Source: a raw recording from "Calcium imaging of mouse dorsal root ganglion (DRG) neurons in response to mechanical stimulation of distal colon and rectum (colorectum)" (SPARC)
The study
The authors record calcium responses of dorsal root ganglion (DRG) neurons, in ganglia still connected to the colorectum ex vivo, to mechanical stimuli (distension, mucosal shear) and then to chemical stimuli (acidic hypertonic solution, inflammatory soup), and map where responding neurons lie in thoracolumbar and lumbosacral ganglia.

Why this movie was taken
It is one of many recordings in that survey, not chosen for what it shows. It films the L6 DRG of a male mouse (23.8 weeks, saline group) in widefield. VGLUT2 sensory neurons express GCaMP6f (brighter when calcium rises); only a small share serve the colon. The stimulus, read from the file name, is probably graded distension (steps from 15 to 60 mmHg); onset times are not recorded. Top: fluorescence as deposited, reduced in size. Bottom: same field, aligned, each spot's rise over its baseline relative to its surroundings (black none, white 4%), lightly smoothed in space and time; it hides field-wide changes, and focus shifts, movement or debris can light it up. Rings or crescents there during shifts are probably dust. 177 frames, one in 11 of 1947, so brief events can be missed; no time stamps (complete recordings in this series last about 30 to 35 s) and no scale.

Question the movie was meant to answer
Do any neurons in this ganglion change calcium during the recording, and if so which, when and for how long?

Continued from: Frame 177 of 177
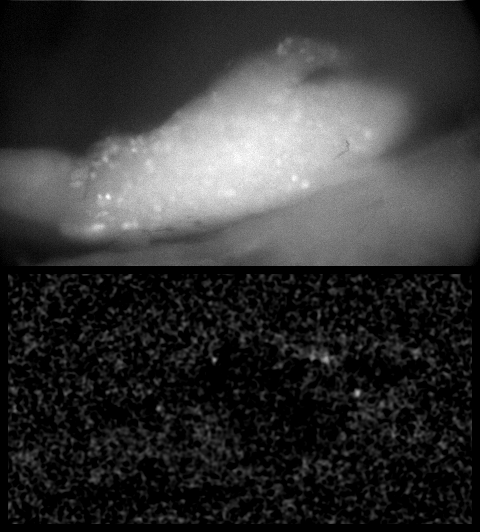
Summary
This L6 ganglion holds sensory neuron somata. When spikes reach a soma, calcium enters through voltage-gated channels and GCaMP6f brightens, then fades as calcium is cleared. Scattered cells first dim together, probably through bleaching. Then the ganglion shifts four times, by about a tenth of a soma's width, from about frames 25, 60, 95 and 130, and returns near frames 51, 87, 122 and 158. Four epochs of about 26 frames, 35 frames apart, match the protocol published for this preparation: steps of 15, 30, 45 and 60 mmHg, each 5 s (PMC6513768). On that reading one frame lasts about 0.19 s and the recording about 34 s.

About ten neurons in the half toward the thread brighten in one or more steps, each typically by 4 to 10%, and fade over 1 to 2 s after release. Bright resting somata beside and among them keep their contrast within about 1%, and several neurons rise while the tissue is still. Calcium therefore explains the signals better than movement, although the steps do move the tissue.

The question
Yes, with good though indirect confidence. The soma across the thread, one toward the middle of the group and a central cell brighten in the first three steps, but weakly or not at all for most of the fourth. A pair near the cleft responds from the first step, late at first, and strongly afterwards. One soma toward the middle is silent in the first step and bright in the next three, and two deeper ones join only from the third. Most fall between steps, except that the soma across the thread stays bright through the first pause. Two other distension recordings of this ganglion show several of the same somata brightening in steps. Outside the steps, two upper-lobe cells are bright in the pause near frames 87 to 98, and one cell near the cleft rises and decays between frames 160 and 176. A soma near the lower border of the crowded end gives one transient, frames 150 to 159. Stimulus times are inferred, not recorded, and one frame in 11 can miss brief events.

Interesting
1. Neurons joined at different steps. If pressure rose in order, the early group would be low-threshold and the late joiners high-threshold muscular afferents, classes both described in L6 (PMC6513768). The early group's failure in the fourth step is unexpected: adaptation, spike failure or a soma leaving focus could do it. Confidence is moderate for recruitment, low for the classes. Repeats in shuffled pressure order, with pressure logged, would test it.

2. Two of the early cells also brighten at the onset of mucosal shear in another recording, by about 7 and 11%. Afferents answering both stimuli are called muscular-mucosal (PMC6513768). Confidence is moderate, since matching rests on position. Alternating both stimuli in one recording would test it.

3. A lobe cell, its neighbour and one cleft cell brighten as a step is released. They may answer relaxation of the wall, or fire on their own; the first lobe cell gives repeated bursts in another recording. Adjacent somata can also be coupled, and neuron-to-neuron coupling rises in an inflamed-colon model (PMC4602093), which this saline animal need not show. Confidence is low. Many repeated steps, with and without gap-junction block, would decide.

